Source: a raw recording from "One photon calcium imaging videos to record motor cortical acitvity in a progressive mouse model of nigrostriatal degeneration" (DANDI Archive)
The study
The authors use MitoPark mice, which progressively lose nigrostriatal dopamine neurons, and controls, imaging primary motor cortex (M1) repeatedly at several ages in freely moving animals during a reach-to-grasp task.

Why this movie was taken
It is one of many sessions collected to follow M1 activity over time. This is control mouse ncb1847 at the 18-week age point; cells are listed as layer 5 intratelencephalic neurons. Viral CaMKII-GCaMP6f labels excitatory neurons (brighter when calcium rises), viewed from the side through an implanted prism lens with a head-mounted one-photon microscope. Left: fluorescence, with out-of-focus glow; any blood vessels look dark. Right: same field, local dF/F above each pixel's 25th percentile, from -0.2% (black) to +3.0% (white); active neurons appear as bright spots, but vessel edges can show with motion or width changes. Field-wide changes are removed from the right panel. Excerpt of 59.45 s (171 frames) from a longer recording taken at 20 Hz; 7 raw frames averaged per frame (about 0.35 s), so fast events are blurred. No motion or bleaching correction. Reach times and spatial scale are not given; orientation may be rotated or mirrored.

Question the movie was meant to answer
Where and when do local calcium signals change in M1 of this control mouse during the session, and how are they distributed across cells and time?

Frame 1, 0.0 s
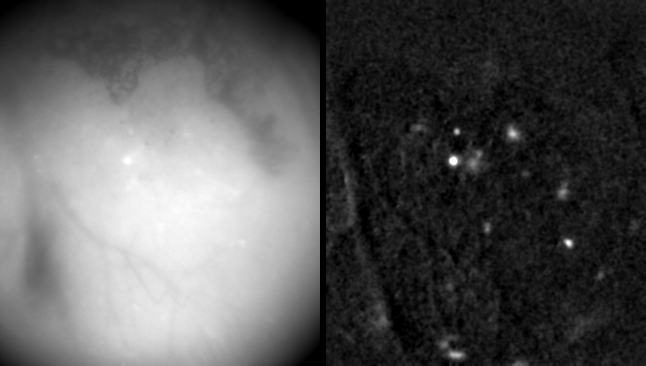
This is primary motor cortex of a control mouse, where layer 5 intratelencephalic neurons carry motor signals to other cortical areas and to the striatum on both sides (PMC6120881). They are driven by cortical and thalamic excitation and modulated by dopamine, which in rats reaches M1 mostly from the ventral tegmental area and less from the substantia nigra (PMC3791680). MitoPark mice progressively lose nigrostriatal dopamine neurons, so this animal supplies the intact comparison. When these neurons spike, voltage-gated channels admit calcium, which GCaMP6f binds and reports. Pumps and exchangers then clear the calcium, and fluorescence typically falls over hundreds of milliseconds, longer after a burst. The recording probes which cells become active, when, and whether they do so together.

At this moment activity is sparse: roughly ten local sources stand above their own baselines while most of the labelled tissue is quiet. The strongest is a compact, soma-like spot that reaches the top of the dF/F scale and is also distinct in raw fluorescence; a smaller source lies close by. The hazier patch beside it is probably a deeper cell or mixed dendrites and axons. Active sources are scattered across the field rather than confined to one cluster. The long streak beside the dark vessel-like band more likely reflects motion or vessel width than spiking. One frame cannot show whether these calcium signals are rising or decaying, or whether the mouse is reaching.

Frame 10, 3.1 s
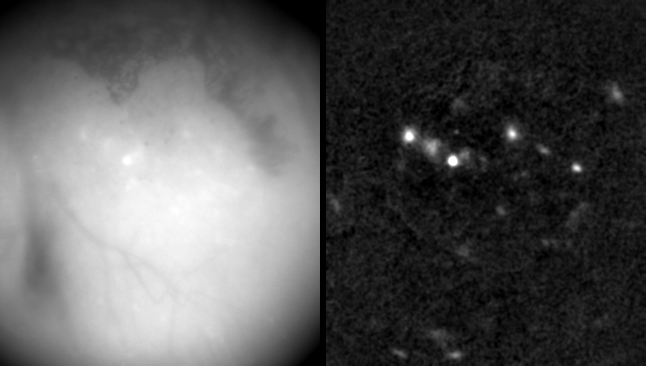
The active set of M1 neurons turned over within three seconds, with some cells falling silent as others fired. The soma-like cell at the far side from the vessel-like band decayed steadily and was gone by about 2 s, as expected when spiking stops and calcium is cleared. The small source near the brightest cell faded too.

The brightest cell dimmed until 1.4 to 2.1 s and then climbed back to the top of the scale by 2.8 s, so it probably fired a fresh burst. Over the same step a neighbouring soma emerged sharply from faint haze, and another previously active cell recovered. Near-synchronous rises suggest shared cortical or thalamic drive, though one coincidence could be chance, and the haze between the two close cells may be scattered light or neuropil. Other sources were briefer: one beside the brightest cell peaked near 2.1 s and had largely faded by 2.8 s. The streak along the dark band has faded, but that does not settle whether motion or vessel width caused it.

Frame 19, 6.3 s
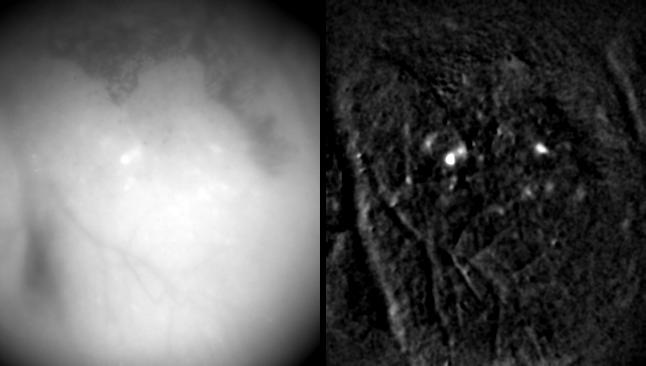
M1 activity broadened briefly and then thinned before the animal moved. The soma that had emerged sharply and the cell that recovered with it decayed together and were faint by 4.9 s, so whatever drove them probably did not last. Around 3.8 to 4.5 s other neurons overlapped with them, including a cell toward the dark tissue on the far side, bringing about a dozen sources above baseline, the most so far. The source beside the brightest cell, seen near 2.1 s, brightened again, peaked at 4.5 s and had largely faded by 5.9 s, so it probably fired a second burst. The hazier source between them strengthened steadily over the same seconds. Its separate time course argues that this is another cell or process, not just scattered light from the brightest cell, which stayed active.

At 6.3 s the tissue shifted beneath the lens: paired light and dark edges appear abruptly along many vessels, which favours motion over dilation and makes motion likelier for the first frame's streak. The animal probably moved, but this cannot be called a reach. The far-side cell active at 3.8 s brightens strongly again, in raw fluorescence too; it had already begun to rise at 5.9 s, before the shift, so it probably fired. Faint spots gained or lost in this frame are unreliable.

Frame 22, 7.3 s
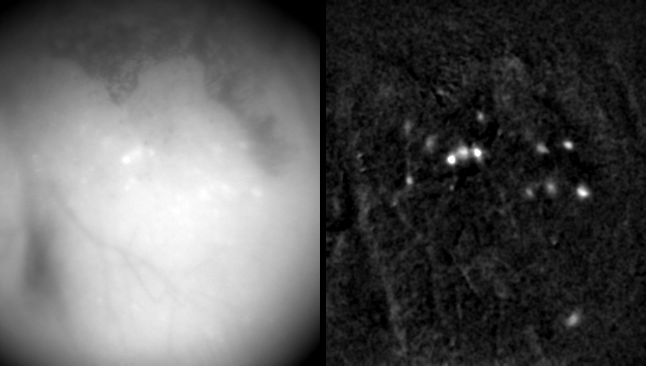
A different set of M1 neurons fired in the second after the tissue shift, joining in steps rather than all at once. At 6.6 s three cells began strong rises: one beside the hazy source, one just beyond the distant cell that brightened at 6.3 s, and one below that pair. All three were bright by 7.0 s. The last two had each shown a weaker, brief transient in the seconds before, so movement did not simply switch on silent cells. A fourth, far from the rest, appeared at 7.0 s and strengthened by 7.3 s. The 6.3 s cell meanwhile decayed, as expected after a brief burst.

Because several earlier sources were fading, the newcomers largely replaced them: about ten sources were active afterwards, up from about seven just before the shift but no more than near 4 s.

The vessel edges had largely faded by 7.3 s, so the tissue had nearly returned to position, yet the new sources remained, and the first three are also distinct in raw fluorescence. They are therefore probably real calcium transients. Their timing suggests movement-related drive, from motor command, sensory feedback or arousal, with different cells joining at different moments. One episode cannot separate these from coincidence, and 0.35 s averaging hides the exact firing order.

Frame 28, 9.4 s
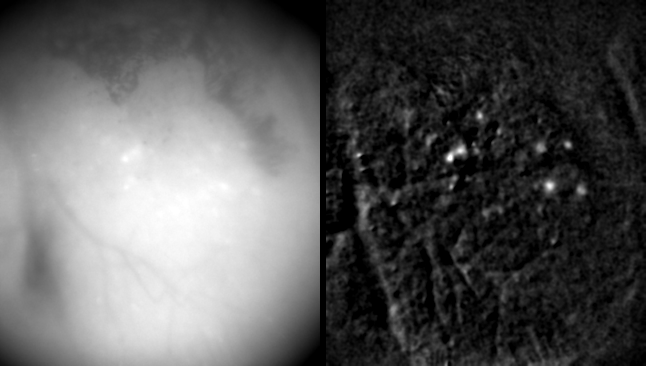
The neurons recruited after the 6.3 s tissue shift are dropping out at different times, so the episode ends as gradually as it began. The cell beside the hazy source stayed bright until 8.0 s, then faded almost completely by 9.4 s. The isolated far cell followed a similar course, while the cell below the distant pair dimmed more evenly. These declines fit calcium clearance after spiking slows or stops, with longer-lasting signals probably reflecting longer bursts.

Other neurons kept firing or joined. The immediate neighbour of that dimming cell strengthened and is now the brighter of the two, so nearby cells do not share one time course. The distant pair brightened by 8.4 to 8.7 s, then weakened. The brightest cell and its hazy neighbour remained active.

Vessel edges had nearly vanished by 7.7 s but returned from 8.4 s, strongest at 9.1 to 9.4 s, so the animal probably moved again. No comparably broad recruitment accompanies this second shift, weakening a simple movement-drives-activity account. The faint new patch from 8.7 s may be motion.

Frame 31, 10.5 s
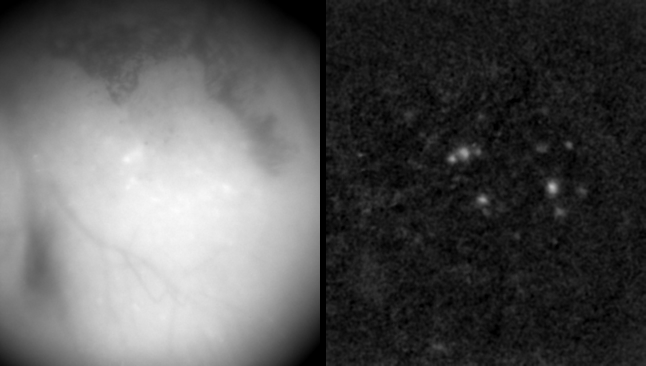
M1 activity is narrowing to a few neurons while two others join late. The cell above the hazy pair faded steadily from 9.4 s and is almost gone. The distant pair and the dimming cell below it also weakened, as expected when spiking slows and calcium is cleared. That last cell's neighbour stayed bright throughout, so it probably kept firing or is ending a long burst. The formerly brightest cell also lost signal, leaving its hazy neighbour the stronger of the two.

A new soma-like source below that pair was faint at 10.1 s and bright by 10.5 s. A weaker one appeared beneath the sustained bright cell at 10.5 s. Vessel edges vanished by 9.8 s, returned faintly at 10.1 s and are gone now, so motion is unlikely to explain these rises. They could be delayed responses to the earlier movement or unrelated firing; two cells cannot decide. Several sources outlasted the shift, so the 9.4 s activity was not mainly a motion effect.

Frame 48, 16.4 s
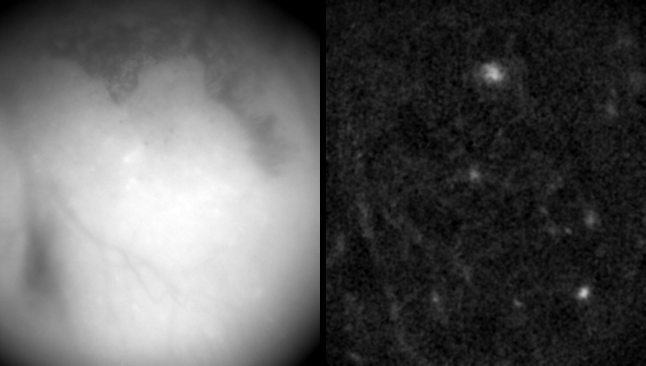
M1 activity moved to a largely different set of neurons, passing through a lull near 13 s. The hazy pair faded gradually and was barely visible by 14.3 s, as did the sustained bright cell by 15.4 s. Declines spread over several seconds are slower than GCaMP6f typically falls after spiking stops, so these cells probably tapered their firing. The late-joining soma below the pair instead had largely faded by 11.5 s, fitting a brief burst.

Tissue motion at 11.2 to 11.5 s brought only two brief new transients, one central and one low in the field, and the lull followed, so movement alone again did not produce broad recruitment.

Neurons in previously quiet areas then took over. A broad source near the dark tissue border was bright by 14.3 s, weakened from 15.0 to 15.7 s and recovered by 16.4 s, suggesting renewed firing in a defocused cell or small cluster. A small lower cell switched on sharply at 14.7 s and faded by 16.1 s. A compact distant cell strengthened between 15.4 and 16.4 s, while a soma between these areas peaked near 15.4 s. Such staggered timing suggests separate inputs. Faint vessel streaks now probably reflect motion.

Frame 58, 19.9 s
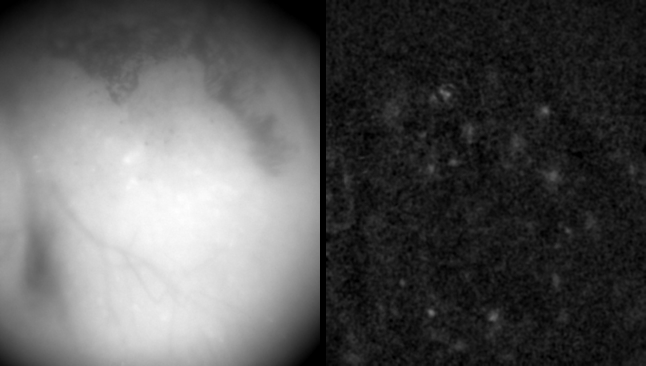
M1 passed through another lull and then shifted from a few strong sources to many weak ones. The compact distant cell halved between 16.4 and 17.5 s and was faint by 18.5 s, as expected after a burst. The broad source near the dark border faded at almost the same pace, though it stayed visible until 19.2 s, so both probably slowed or stopped firing at about the same time rather than one tapering longer.

A small tissue shift at 17.1 s brought no new cells and was followed by this quiet period, as at 11.5 s. From 18.9 s, scattered neurons joined in steps: several central sources appeared by 19.2 s, then others farther away by 19.9 s. A patch appearing with them lies on the mottled notch of the dark border, where slight displacement also makes texture, so it is uncertain. Two of the central spots persisted but dimmed, and a third vanished. Their weak signals suggest few spikes or defocused cells. Faint vessel edges at 18.9 to 19.2 s make some early rises uncertain, but most edges have now faded while sources remain. Shared input could explain this dispersed recruitment, though the staggered onsets argue against one synchronous volley.

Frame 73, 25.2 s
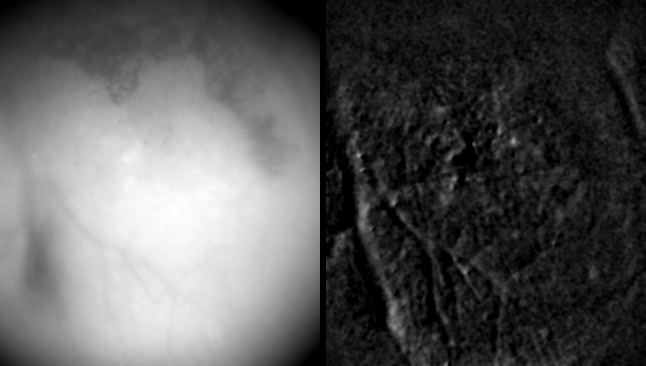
M1 activity passed rapidly among small, scattered groups of neurons, with most cells on for only about a second. The most sustained was the distant cell already faintly active at 19.9 s: it peaked near 21.0 s, was still clear at 21.7 s and faint by 22.4 s. A compact central source peaked at 21.0 s, had more than halved by 21.7 s and was gone by 22.4 s, fitting a few spikes followed by calcium clearance. Around 22.0 to 22.8 s several small central sources were on together with a cell near the large dark band, then faded. A lower cell followed at 23.4 to 23.8 s. Two upper central cells rose within the same step at 24.5 s. The near-coincident rises could reflect shared input, while the rapid turnover between groups suggests largely separate drive.

At 25.2 s the tissue shifted, giving the strongest vessel edges of these recent episodes, so the mouse probably moved. The dark patch near the brightest raw-fluorescence cells probably reflects their displacement, not inhibition. Only one of the 24.5 s cells remains clearly visible; its partner cannot be judged. Whether recruitment follows, as after 6.3 s, is still open.

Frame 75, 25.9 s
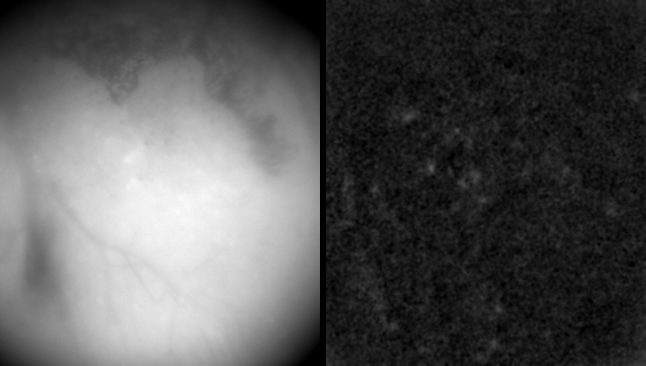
M1 has settled after the movement without a strong recruitment: a few scattered neurons are weakly active and most labelled tissue is quiet. The vessel edges had weakened by 25.5 s and are almost gone at 25.9 s, so the tissue returned to position within about 0.7 s. The dark patch beside the brightest raw-fluorescence cells shrank in step, which supports displacement rather than inhibition. The cell that remained visible from 24.5 s faded by 25.5 s, as expected when spiking stops and calcium is cleared.

A patch near the dark tissue border appeared at 25.5 s and persists more weakly, so it probably reflects a few spikes in a defocused cell. A compact source and a hazier one now flank the former dark patch, but residual displacement could contribute there. After the 6.3 s shift, several cells were bright within 0.7 s. None match that here, again suggesting that movement alone does not set recruitment, although later responses remain possible.

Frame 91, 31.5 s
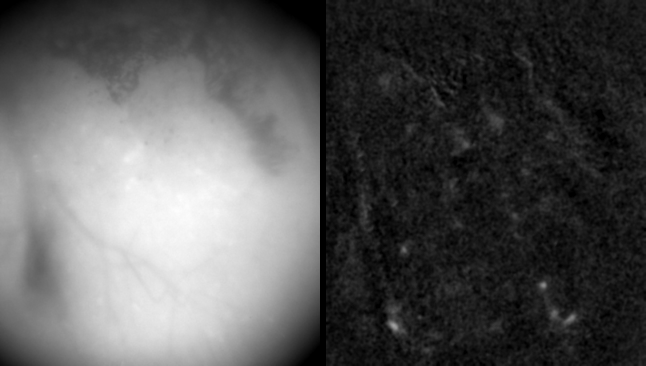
For about four seconds M1 output in this field was dominated by two neurons, which then gave way to a different, more distant set. The compact one was already faintly active at 25.9 s, as the tissue settled, and climbed until about 27.6 s; the elongated one rose from 26.2 s and peaked near 26.9 s. A delayed response to the movement is possible, but two cells are weak evidence. The elongated cell's signal lingered until 29.7 s, slower than GCaMP6f clearance alone, so its firing probably tapered. The compact one dimmed by 28.7 s, brightened again at 29.7 s and then faded, fitting at least two bursts. Beyond the fading elongated cell, toward the dark border, a neighbour was bright by 30.4 s, so nearby cells again followed separate time courses.

By 31.5 s all three are gone and tissue has shifted slightly, with edges along the dark borders. Three compact sources together far below the earlier pair are probably newly active neurons. The bright source near the end of the dark band, faint from 30.8 s, and the hazy patches by the brightest raw-fluorescence cells are less certain. Whether these signals outlast the motion will test this.

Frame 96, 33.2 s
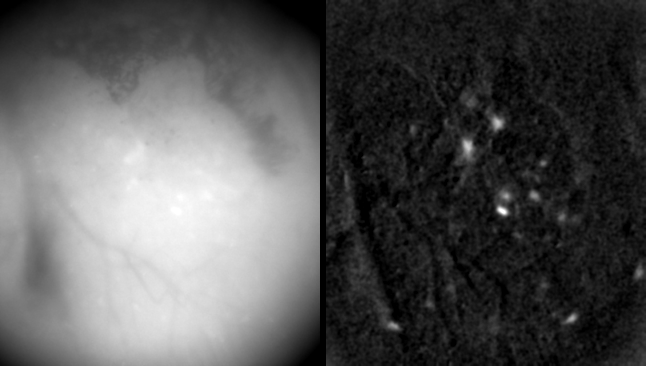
M1 neurons were recruited in overlapping steps during this movement, the broadest response since the 6.3 s shift. The patches by the brightest raw-fluorescence cells, uncertain at 31.5 s, strengthened one after the other: the one nearer the dark border was bright by 32.2 s, its neighbour by 32.9 s. A central soma emerged at 32.2 s and topped the scale by 32.5 s, while weaker sources joined around it, one strengthening only at 33.2 s.

Vessel edges were strong at 32.5 s, almost vanished at 32.9 s and returned with reversed contrast at 33.2 s, so the tissue swung back and forth. The sources stayed bright when the edges vanished, and several are distinct in raw fluorescence, so most are probably real calcium transients. Sustained movement may bring shared command, sensory or arousal drive that brief shifts lacked, though this is a guess.

Of the three far cells, one persisted while two faded, fitting briefer firing. The source at the band's end also outlasted the edges, favouring a neuron.

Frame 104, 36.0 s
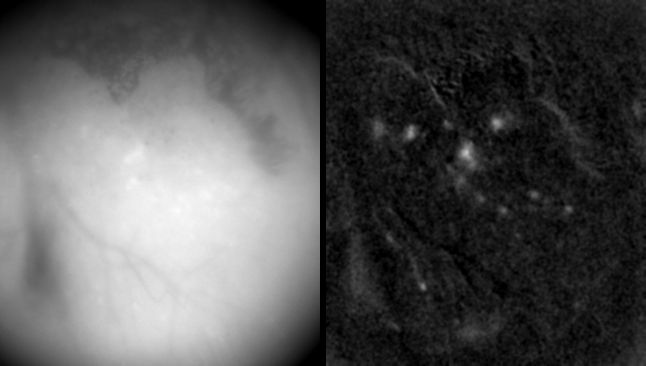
M1's broad recruitment gave way to a relay among fewer neurons. The central soma that had topped the scale dimmed sharply by 34.3 s and is now faint, consistent with reduced spiking and calcium clearance. Over the same step, its smaller neighbour, the cell nearer the dark border and a soma farther toward the large dark band all strengthened. Vessel edges had mostly faded then, so these are probably real transients. Their shared rise suggests some common drive, but they then declined at different rates. A small cell beside the band brightened only briefly, fitting few spikes.

The hazy patch dimmed but never fell silent, so its cell or cells probably kept firing. The lower distant cell was nearly gone by 34.6 s.

The tissue shifted again by 35.7 s, and edges persist now. A new hazy source beyond the soma near the band has lasted two views, so a defocused neuron is plausible. The faint chain below the hazy patch and the spot along a vessel streak are less certain. No broad recruitment has followed yet.

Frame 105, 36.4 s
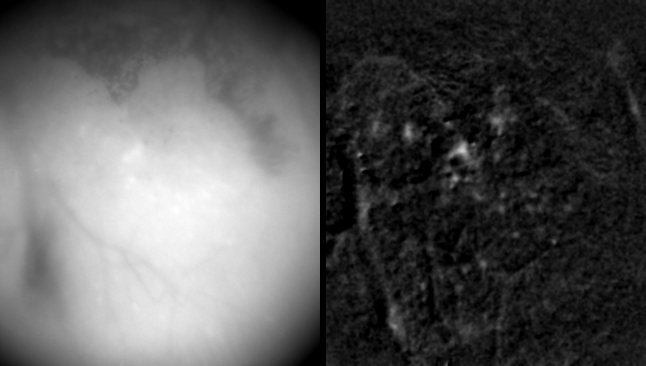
The mouse is probably still moving, and the tissue has swung in a new direction, so this step says more about displacement than about M1 firing. Edges now run along both sides of the large dark band, dark on one flank and bright on the other, while the diagonal vessel streaks have faded. The spot on one of those streaks vanished with it, so it was probably motion rather than a neuron.

The brightest raw-fluorescence cells now show bright and dark patches side by side, as expected when bright somata slide off their resting positions. The hazy patch there probably remains active, but its new shape cannot be read as calcium change. The soma toward the band is still distinct, favouring continued or slowly clearing calcium. The cell nearer the dark border, the hazy source beyond the soma and the faint chain all look weaker, but displacement could contribute. The small spots lower down are too weak to call recruitment; settled tissue is needed to judge them.

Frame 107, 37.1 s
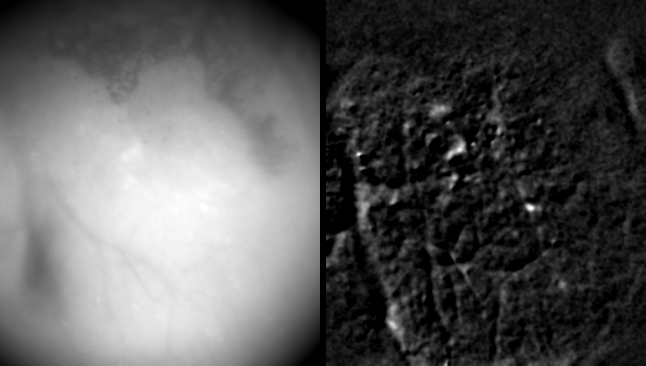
At least one M1 neuron joined during this movement. A compact soma on the far side of the brightest raw-fluorescence cells from the dark band emerged by 36.7 s and nears the top of the scale at 37.1 s. It is also distinct in raw fluorescence and lacks an equally strong dark partner, so fresh firing is more likely than displacement. A hazier patch beneath the notch in the dark tissue border strengthened over the same steps and may be a defocused cell, but bright tissue sliding toward the notch could mimic it.

The soma toward the band faded sharply by 36.7 s, fitting calcium clearance after firing slowed, though displacement may exaggerate the drop. The cell nearer the dark border has also lost its distinct shape.

Edges along the large band and the finer vessels have strengthened without reversing, so the tissue is being held off its resting position, perhaps by a sustained posture. One convincing recruit is not a broad response.

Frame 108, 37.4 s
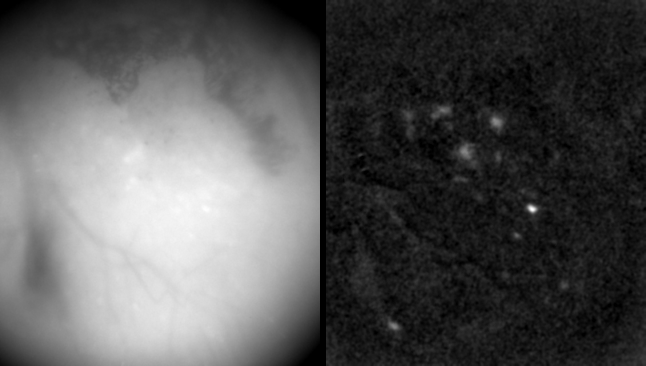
M1 still has a scattered set of active neurons now that the movement has ended, so the activity was partly masked by displacement rather than created by it. Vessel edges strong at 37.1 s have all but vanished within one step: the tissue snapped back to rest, ending the held posture suggested earlier.

The compact soma that joined at 36.7 s stays at the top of the scale and is distinct in raw fluorescence, confirming a real calcium transient, probably with continued firing. The hazy patch by the brightest raw-fluorescence cells also persists, as does the one beneath the notch, which now favours a defocused neuron over sliding tissue. A spot below the large dark band, hard to separate from its bright edge before, also remains and is probably a cell.

The rounded source farther along the dark border is the cell nearer that border that was active before the shift; it has reappeared in the same place and is brightening, so displacement hid at least part of its signal, perhaps with a fresh burst. A small source below the compact soma is also clear, but motion may have hidden its onset. The spot beside the band's upper part vanished with the edges, so it was probably displacement.

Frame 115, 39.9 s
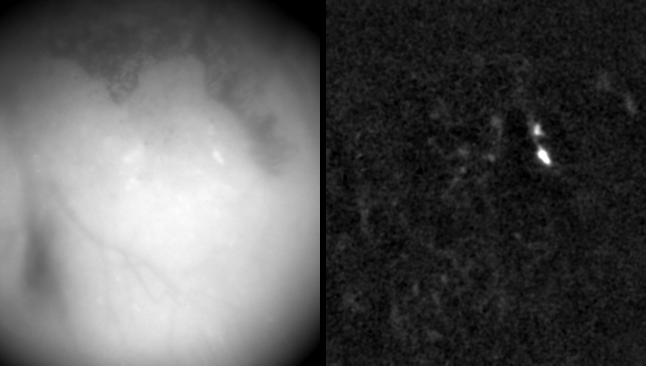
M1 output has concentrated in two neighbouring sources near the dark tissue border while the scattered set fell quiet. The compact soma dimmed from 37.8 s and was almost gone by 39.2 s, as expected when firing slows and calcium is cleared. The rounded source along the border instead strengthened until about 38.1 s, then faded over nearly two seconds, so it probably tapered its firing. The spot below the large band gained a brief neighbour at 37.8 s, and both were lost by 39.2 s.

The pair rose between 38.5 and 39.5 s. The elongated cell led by about 0.7 s; its position and shape match the elongated cell that dominated near 27 s, so the same neuron has probably been recruited again. The upper source followed and both were bright by 39.5 s. Both are distinct in raw fluorescence without strong vessel edges, so calcium entry explains them better than displacement. Sustained brightness suggests bursts. The lag allows common input or excitation of one by the other. A faint streak above the upper source, and a fainter bridge between the two, may be dendrites. Unlike the compact soma, which joined during movement, these fired after the tissue had largely settled; two weak, hazy sources across the dark tissue remain uncertain.

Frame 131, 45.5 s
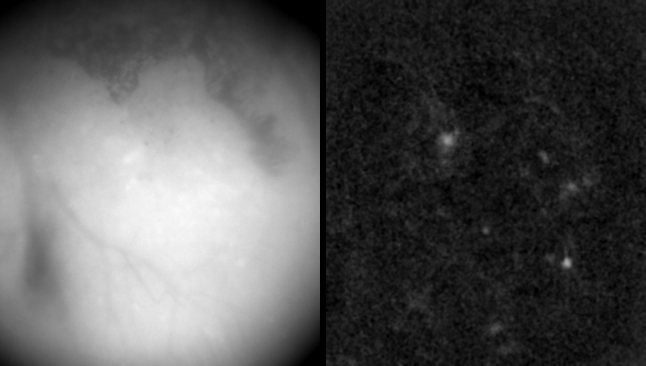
M1 activity passed from one strongly active neuron to a sparse relay of weaker cells. The border pair separated: its upper source was nearly gone by 40.9 s, while the elongated cell, strongest at 40.2 to 40.6 s, took until about 42.0 s to lose half its signal and is now barely visible. That decline outlasts GCaMP6f clearance, so its firing probably tapered. If common input started the pair, it did not set how long each fired. The spot beside them at 41.3 to 41.6 s is offset from the upper source while the elongated cell has not moved, so it is another source; it lies where a neighbour fired at 30.4 s, and is probably the same neuron.

A weak central source faded, then brightened at 42.3 s and was lost by 43.7 s, fitting renewed firing. A lower soma took over at 43.7 to 44.4 s, joined by scattered cells. One of these has since faded as its immediate neighbour lit up. A hazy source near the brightest raw-fluorescence cells is probably defocused. Vessel edges stayed weak in these views, so this turnover needs no obvious movement.

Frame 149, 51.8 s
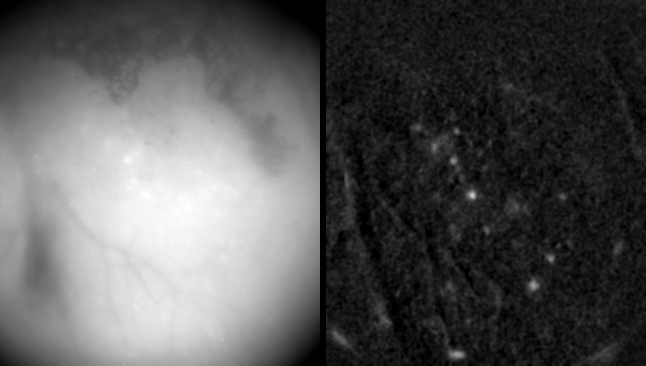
M1 fell almost silent and then recruited several neurons together. The hazy source by the brightest raw-fluorescence cells and the lower soma faded, a few small scattered cells fired briefly at 46.5 to 47.2 s, and at 48.6 s only faint spots remain, among the deepest lulls so far.

By 49.7 s about seven compact sources had appeared within a step or two, together with vessel edges. The displacement is small, far less than at 6.3 or 25.2 s, but the edges persist with the same polarity, so the tissue is probably being held slightly off rest while the active set keeps changing. The cell among the brightest raw-fluorescence cells, the site that was brightest at the start, peaked near 50.4 s and then dimmed. In a row of cells below it, one brightened as others weakened, and most are now faint. A central soma, distinct in raw fluorescence, and two lower cells have since lit up. A steady displacement would not produce this relay, so many are probably real transients. The grouped onset suggests shared drive, perhaps movement-related, reaching further cells later. Static spots, especially the one at the field's lower edge, could still be displacement.

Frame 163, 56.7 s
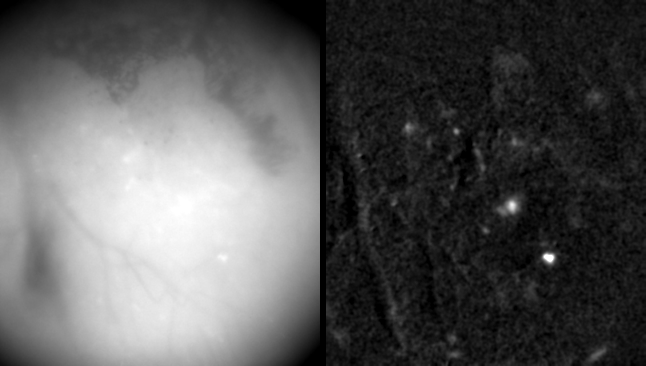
M1's broad recruitment narrowed to two dominant neurons while others fired in turn. Of the two lower cells, the upper one reached the top of the scale near 52.5 s and, beyond that ceiling, its raw fluorescence kept climbing until about 55.6 s before starting to fall at 56.3 s. A rise lasting some four seconds means that it kept firing rather than emitting one brief burst. Its partner faded by 54.9 s, as the central soma had by about 53.5 s.

A second source emerged between them at 52.5 s, irregular at first, then compact and round by 54.9 s, and strongest near 56 s. Overlapping cells or dendrites may have faded around one soma that kept firing. Two widely separated cells, one across the dark tissue and one near the brightest raw-fluorescence cells, were bright together at 54.2 to 54.9 s and then declined, but the first began about a second earlier, which weakens the case for shared input. A small soma against the upper dominant cell flashed near 54.2 s, and another nearer the centre near 55 s.

Vessel edges weakened at 56.0 s while both dominant cells stayed bright, confirming real transients. Edges have returned reversed, so the fine streaks near the brightest raw-fluorescence cells are probably displacement.

